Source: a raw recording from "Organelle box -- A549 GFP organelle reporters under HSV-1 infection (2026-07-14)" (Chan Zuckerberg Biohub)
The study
Live A549 human lung adenocarcinoma cells, each well carrying one GFP-tagged organelle marker, are left uninfected or infected with mCherry-tagged herpes simplex virus 1 (HSV-1) at MOI 3 and imaged by spinning-disk confocal. With this marker, 32 infected fields (wells C3, D3) and 18 uninfected fields (A3, B3) were filmed.

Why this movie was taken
It is one infected field of a systematic collection, not chosen for what it shows. Top left: GFP, labelled ATG101 (autophagosome formation sites), but the name is doubtful; the pattern matches EDC4 (P-bodies) on other plates, so two lines may have been swapped. Top right: label-free phase, one plane. Bottom left: viral mCherry, which fills infected cells, one plane. Bottom right: Hoechst (DNA), one plane. Seven frames, at 0, 3, 6, 9, 12, 15 and 18 h after virus addition; 0.351 µm per pixel. GFP is a maximum projection that may not span the cells' whole depth. Fluorescence is shown at fixed contrast with gamma 0.7; the brightest parts can saturate. There is no correction for bleaching, drift or focus. Cells can move, divide or detach unseen between frames.

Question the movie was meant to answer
Do the GFP marker, cell shape, nuclear DNA staining and viral mCherry signal change over 18 h after HSV-1 is added, and if so when and in which cells?

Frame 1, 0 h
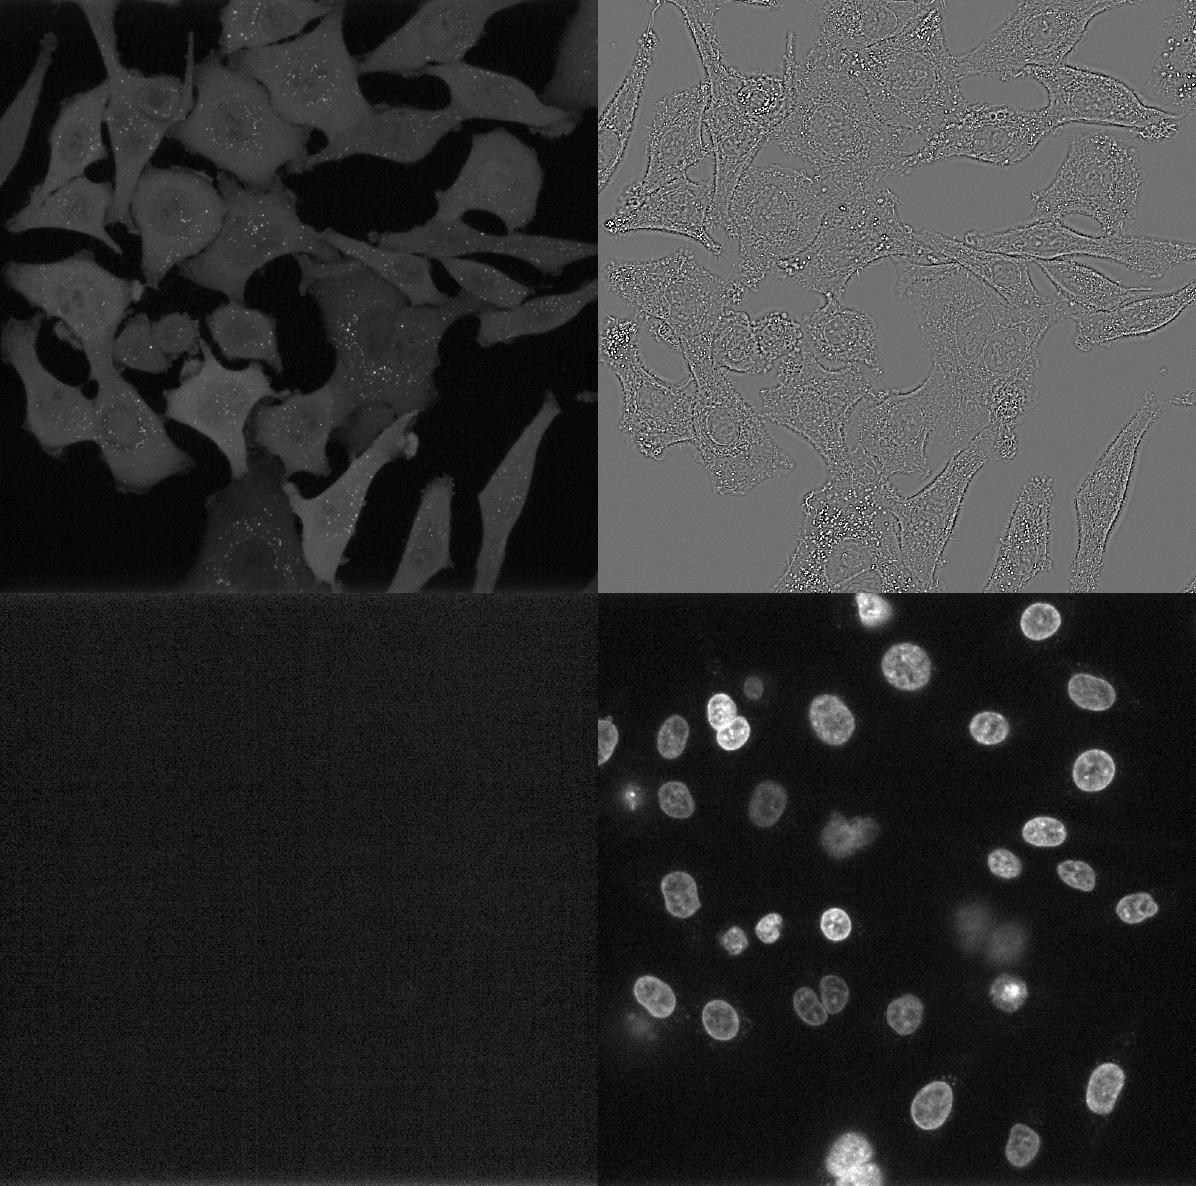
These A549 lung carcinoma cells are still in their pre-expression state: HSV-1 has just been added, and no cell shows viral mCherry above background. That does not rule out bound or entering virus, since mCherry reports later viral gene expression. In other work, HSV-1 capsids travel along microtubules to the nucleus, where viral DNA is transcribed and replicated in compartments that enlarge and push host chromatin toward the nuclear edge.

The GFP-tagged protein is spread through the cytoplasm and also concentrated in small puncta, whose number varies between cells. If it is ATG101, the puncta would be sites where autophagosomes form, a pathway HSV-1 can restrain through ICP34.5. If it is EDC4, they would be P-bodies, which hold mRNA-decapping machinery; the viral nuclease vhs degrades mRNA and could alter them. Scattered puncta alone do not settle the identity.

The cells are attached, some polygonal and touching neighbours, others spindle-shaped with long processes. Most Hoechst-stained nuclei are smooth ovals with patchy chromatin, as in interphase; blurred ones probably lie off the focal plane. Two small adjoining cells with small nuclei may be recent daughters. This is the baseline against which mCherry onset, rounding, chromatin rearrangement and changes in puncta can be judged cell by cell.

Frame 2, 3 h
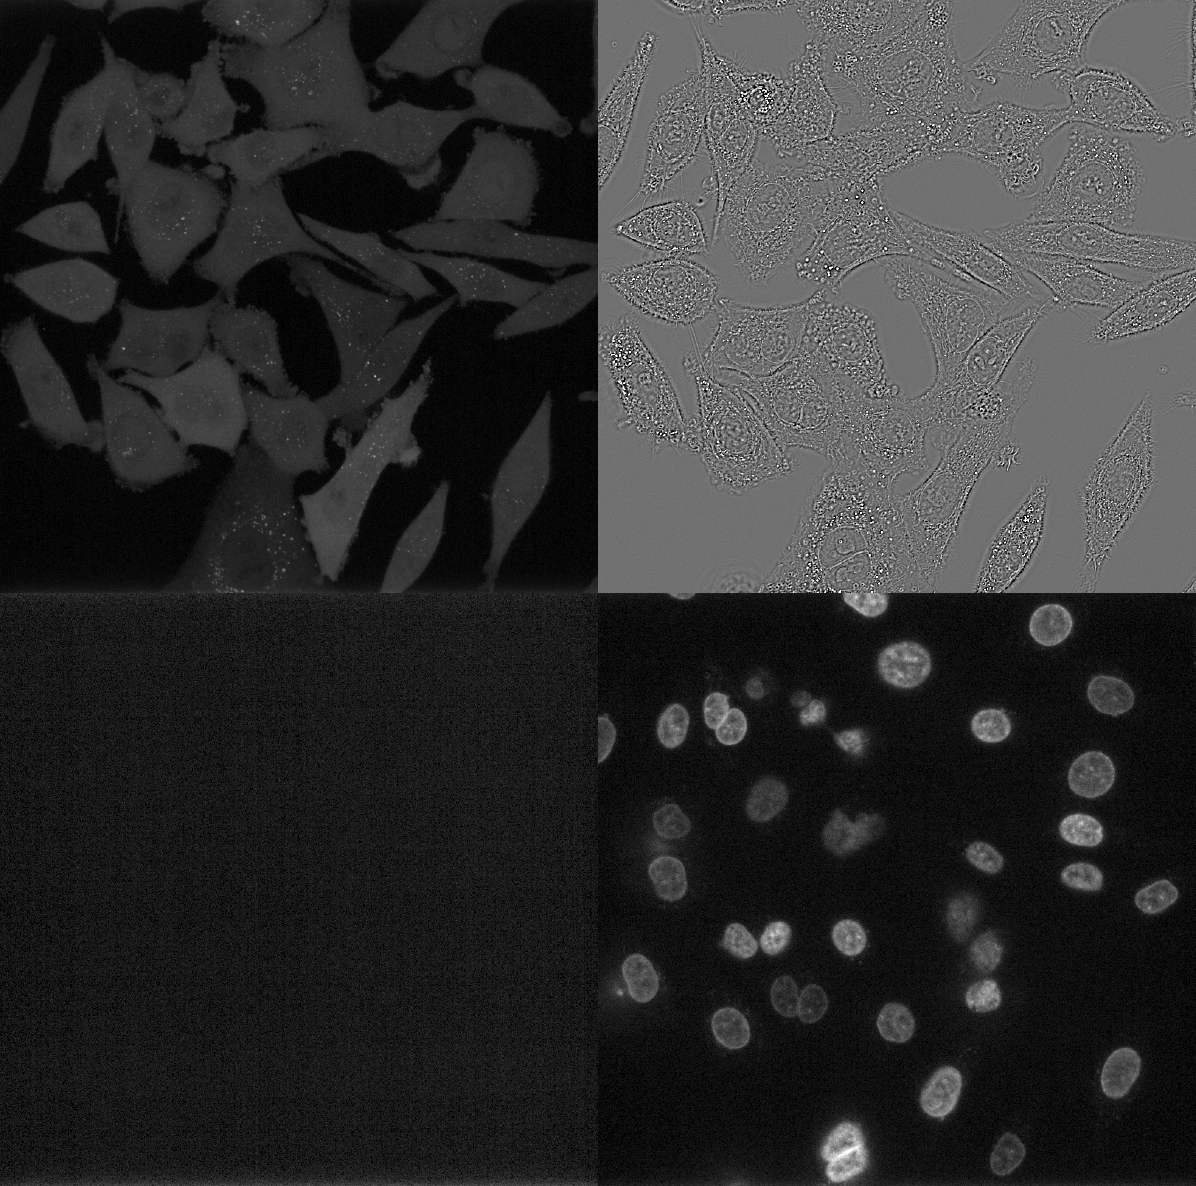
The cells are still not producing detectable viral mCherry 3 h after virus addition. In other work HSV-1 immediate-early genes are active by this time, so entry and early transcription may be under way while the reporter protein is still too scarce or immature to detect.

Host cells keep cycling, but two divisions look troubled. One large flat cell near the top has divided: two separate smaller cells occupy its place, each with a small, irregular nucleus, and a faint Hoechst-stained thread reaches from one nucleus toward the other, probably a chromatin bridge. The suspected daughters noted earlier have flattened and their nuclei have grown, as in early G1, yet the line between them has gone. They now share one outline with two nuclei, so their cytokinesis probably failed or reversed, although tight overlap could look similar.

Several cells have narrowed, and cell cover has slipped from about 60 to 55% of the field, whereas uninfected fields gained ground over these hours. That hints at an early response to the virus. Diffuse GFP has dimmed by about a fifth, but uninfected cells dim similarly by 3 h. Most nuclei look dimmer in Hoechst, without clear marginated chromatin, so this is not evidence of replication compartments.

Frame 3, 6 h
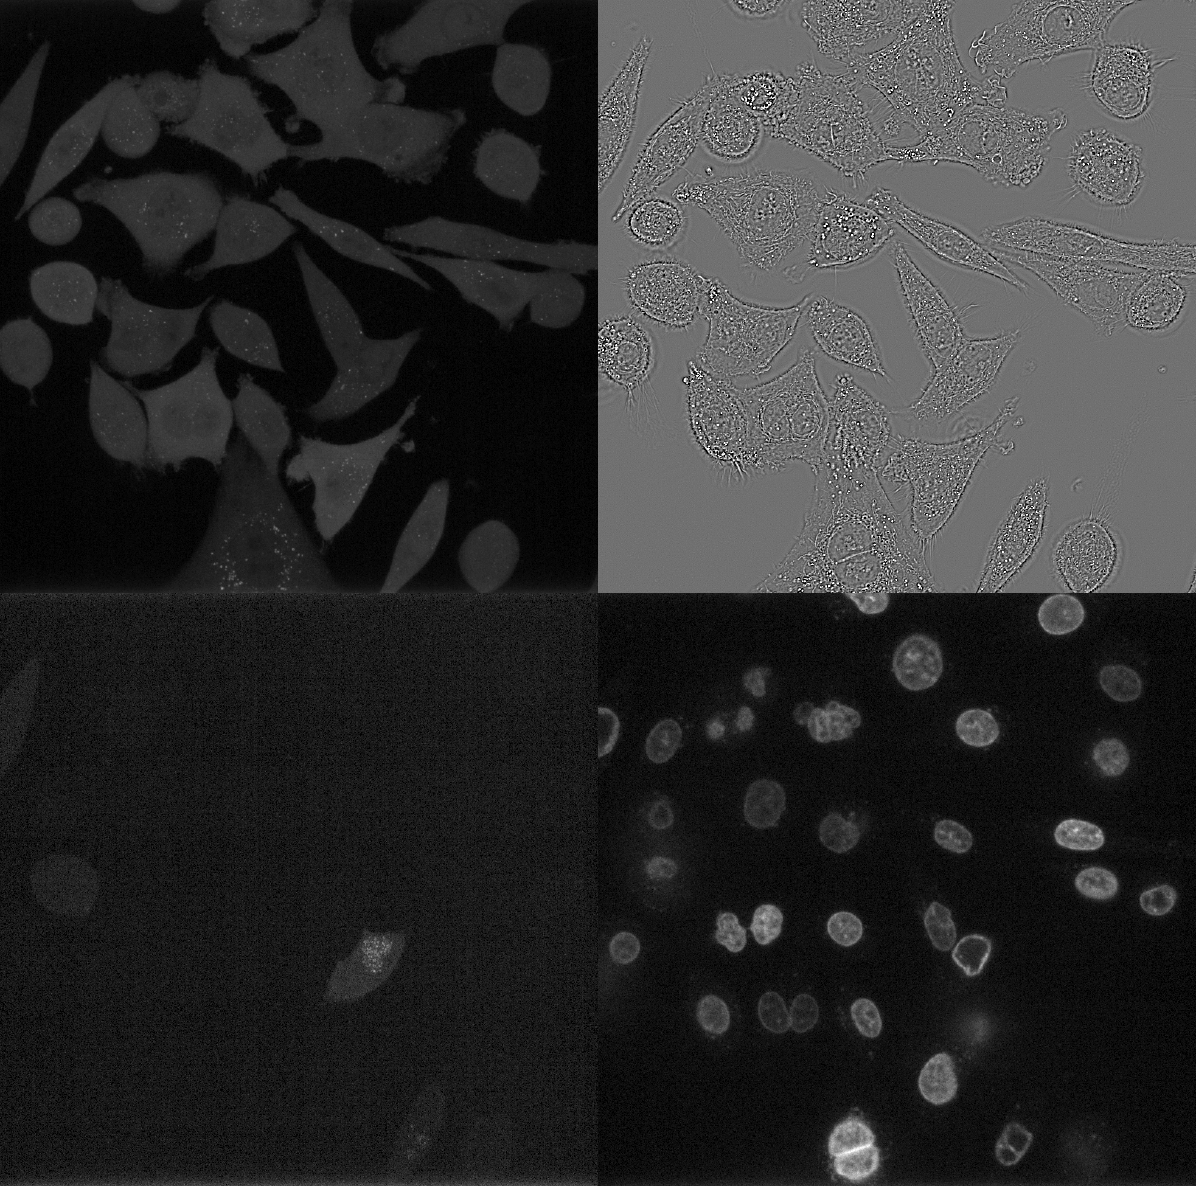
HSV-1 has entered detectable gene expression, but only in some cells: five now carry faint viral mCherry, including a barely positive round cell beside the lower spindle cell. In two, that spindle cell and one in the central right group, mCherry puncta overlap the nucleus, whose Hoechst signal has collapsed to a thin rim, with a septum in the spindle cell. The viral cell at the left edge also has rim-like DNA staining. This fits replication compartments displacing host chromatin; the puncta may be viral assemblies. One rounded cell at the right has a similar rim without visible mCherry, so the reporter may lag or lie off its plane.

Many cells have rounded up on retraction fibres, most lacking mCherry, and cell cover has fallen to about 44% of the field. Uninfected fields kept spreading over the same hours, so exposure to the virus, probably infection before the reporter shows, is the likelier cause. Puncta are sparse in rounded cells yet prominent in the large flat lower cell, so no uniform loss.

The two daughters of the top division have rejoined as one broad cell with a multilobed nucleus. Cytokinesis probably reversed around the chromatin bridge; chromatin caught there delays abscission in other cells [PMC8699595]. Fusion of the daughters is not excluded.

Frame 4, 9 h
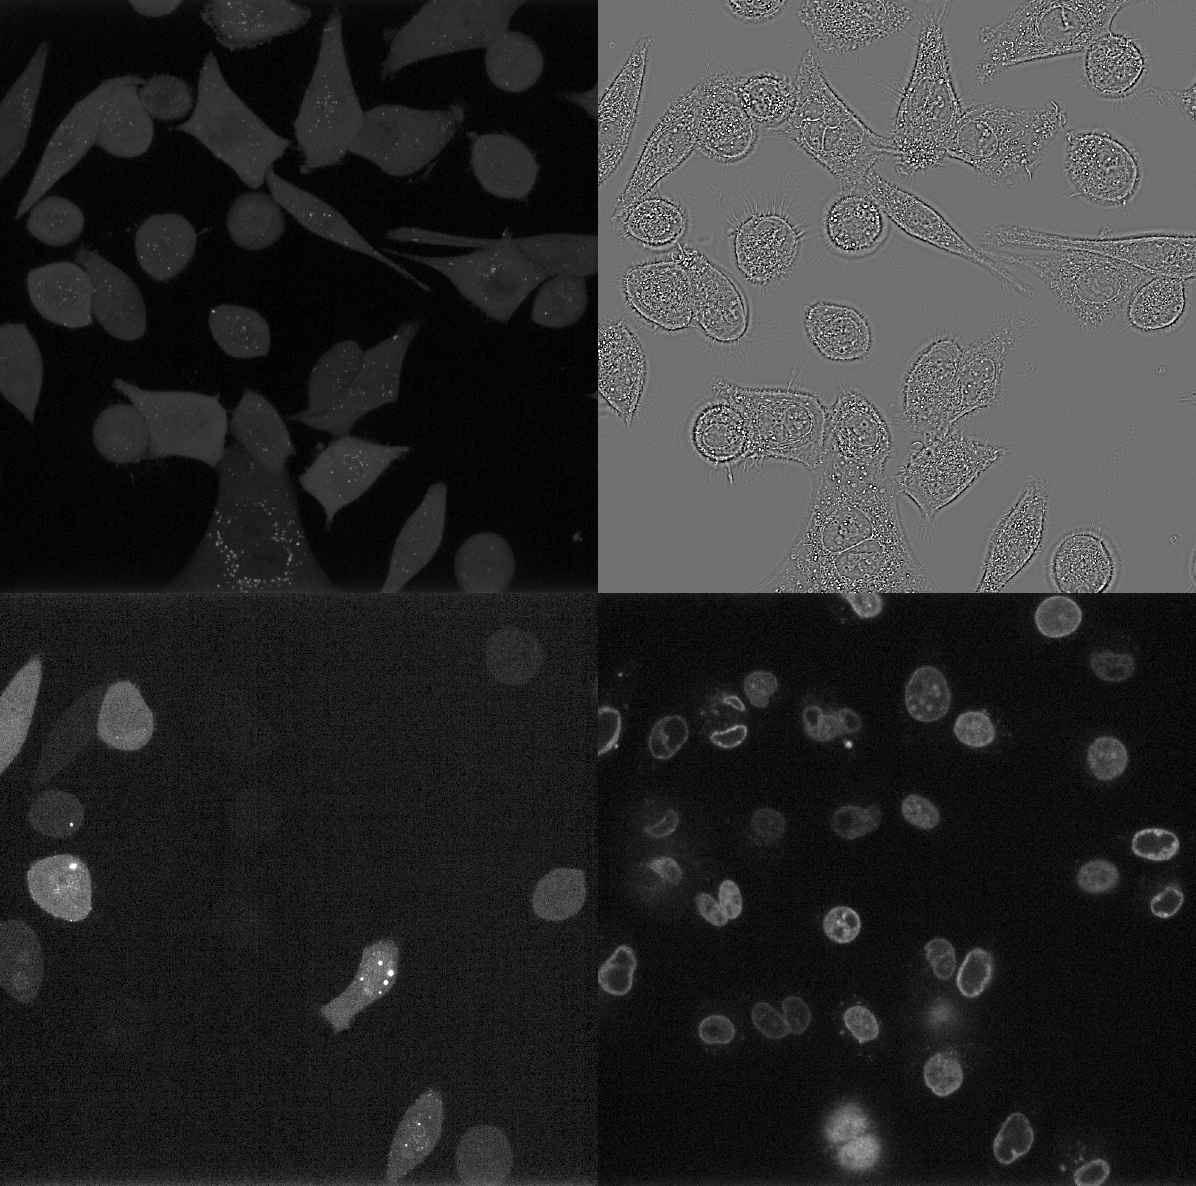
HSV-1 gene expression has accelerated. About 11 cells now clearly carry viral mCherry, up from five, a few more are barely above background, and all five early cells are brighter. Onset is unsynchronised: one rounded cell at upper left went from undetectable to strong within this interval, while its spindle neighbour is barely positive. The rimmed cell at the right that lacked mCherry at 6 h is now positive, supporting reporter lag. A nearby elongated cell has newly developed rimmed chromatin, still without mCherry.

Many positive nuclei show DNA rims or crescents, consistent with enlarging replication compartments. In the lower spindle cell the septum has gone and the hollow has expanded, probably as compartments merged. In the central right cell, fine nuclear mCherry puncta have given way to fewer, larger foci, perhaps coalescing viral assemblies.

Several previously spread cells have rounded without clear mCherry. Interphase cells in uninfected fields stay spread, so rounding probably follows exposure to the virus and can precede the reporter. GFP puncta persist in some positive cells and ring the nuclei of the mCherry-negative flat cell, so infection has not uniformly removed them.

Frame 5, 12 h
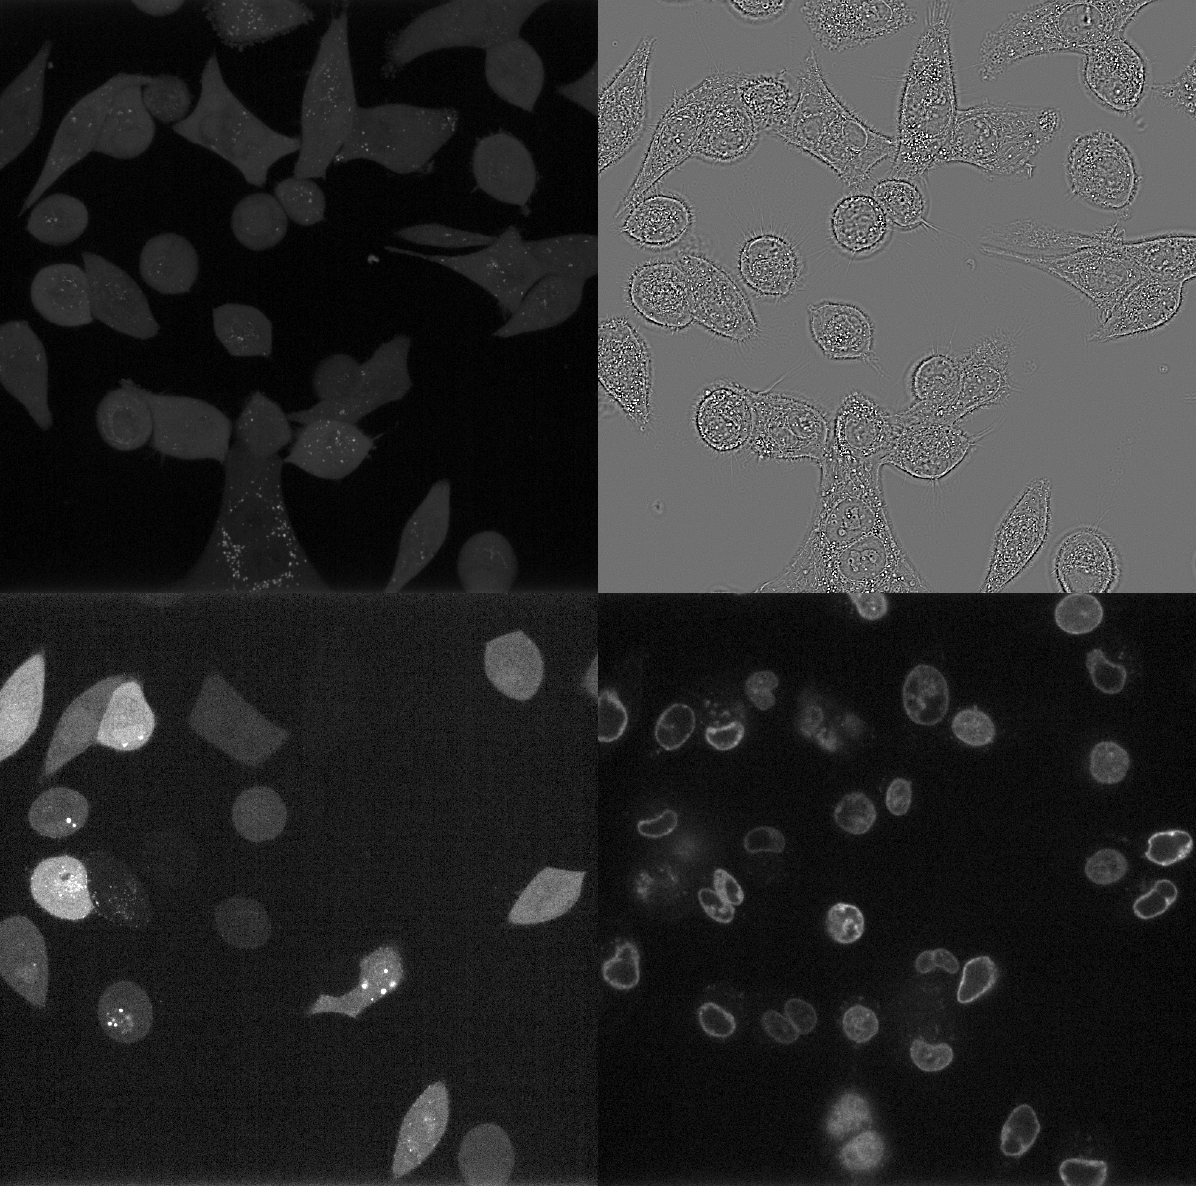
HSV-1 gene expression is still spreading through the population: about 17 cells now carry viral mCherry, up from 11, and most early positives are brighter. The rounded cell beside the polygonal lower-left group went from barely detectable to positive with bright mCherry foci overlying its nucleus, while its chromatin became a rim. This links reporter onset to replication-compartment growth, though the elongated right-hand cell remains rimmed without mCherry.

Next to the brightest left cell, the binucleate cell formed from the earlier small pair has gained scattered mCherry puncta with little diffuse signal. These could be particles passed across the contact, but both its nuclei, mottled at 9 h, now hold hollows edged by DNA, which favours its own infection.

Rounding is partly reversible and does not track the reporter simply. Two rounded positive cells at the right have re-spread or turned angular, whereas the mCherry-negative central spindle cell has rounded up.

GFP puncta remain dense in the negative flat cell. In two positive round cells, the newly positive one at lower left and one at lower right, the GFP marker now forms fine threads, circling the nucleus in the first, perhaps a reorganised marker compartment.

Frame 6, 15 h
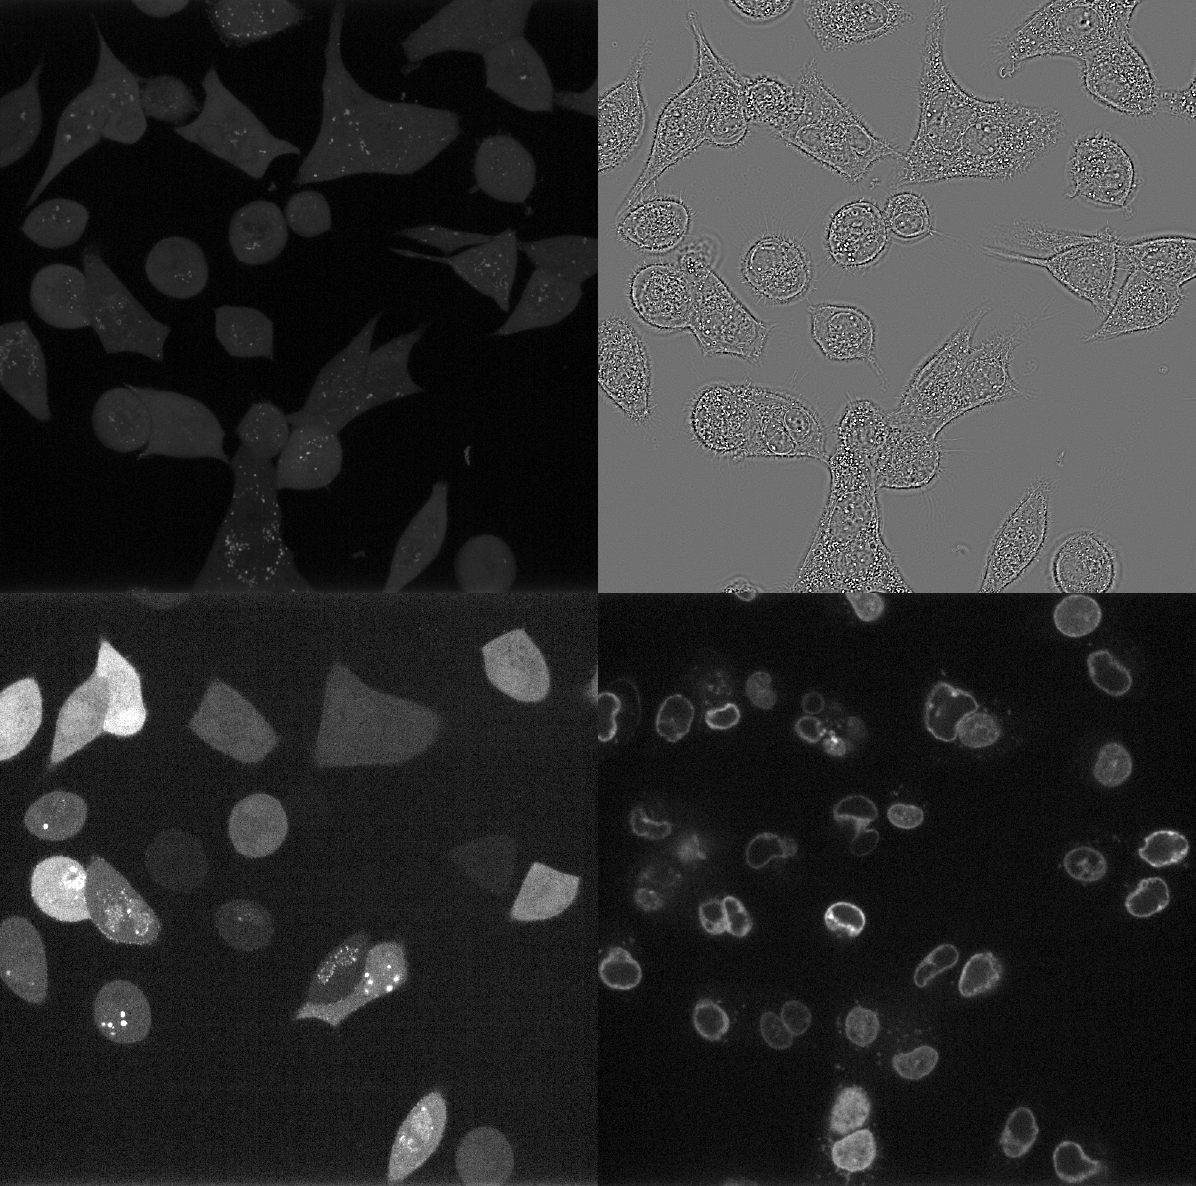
HSV-1 is still recruiting cells, with about 20 now carrying viral mCherry, and two upper cells have probably fused. Both were mCherry-negative at 12 h; their separate outlines have become one broad cell with continuous GFP, newly uniform mCherry and two touching nuclei, one rimmed and one still mottled. HSV-1 glycoproteins such as gB can drive fusion; one cell's mCherry could then fill both, although tight overlap is not excluded.

The punctate binucleate neighbour of the brightest left cell has gained diffuse mCherry, clusters over both nuclei and a row of puncta along its outer edge, favouring its own infection over passive transfer. Beside the central right cell, a formerly negative round cell has re-spread and shows clustered mCherry puncta over its nucleus with weak diffuse signal, so puncta can precede strong diffuse signal.

Replication compartments probably enlarged in two central round cells, whose patchy chromatin became rims around hollows. The negative flat cell keeps unrimmed nuclei and dense GFP puncta. The GFP threads of the two round cells have largely given way to puncta, while a positive cell at the left edge, nearly free of them at 12 h, now holds a dense thread network. The reorganisation therefore looks transient in each cell, though focus may contribute.

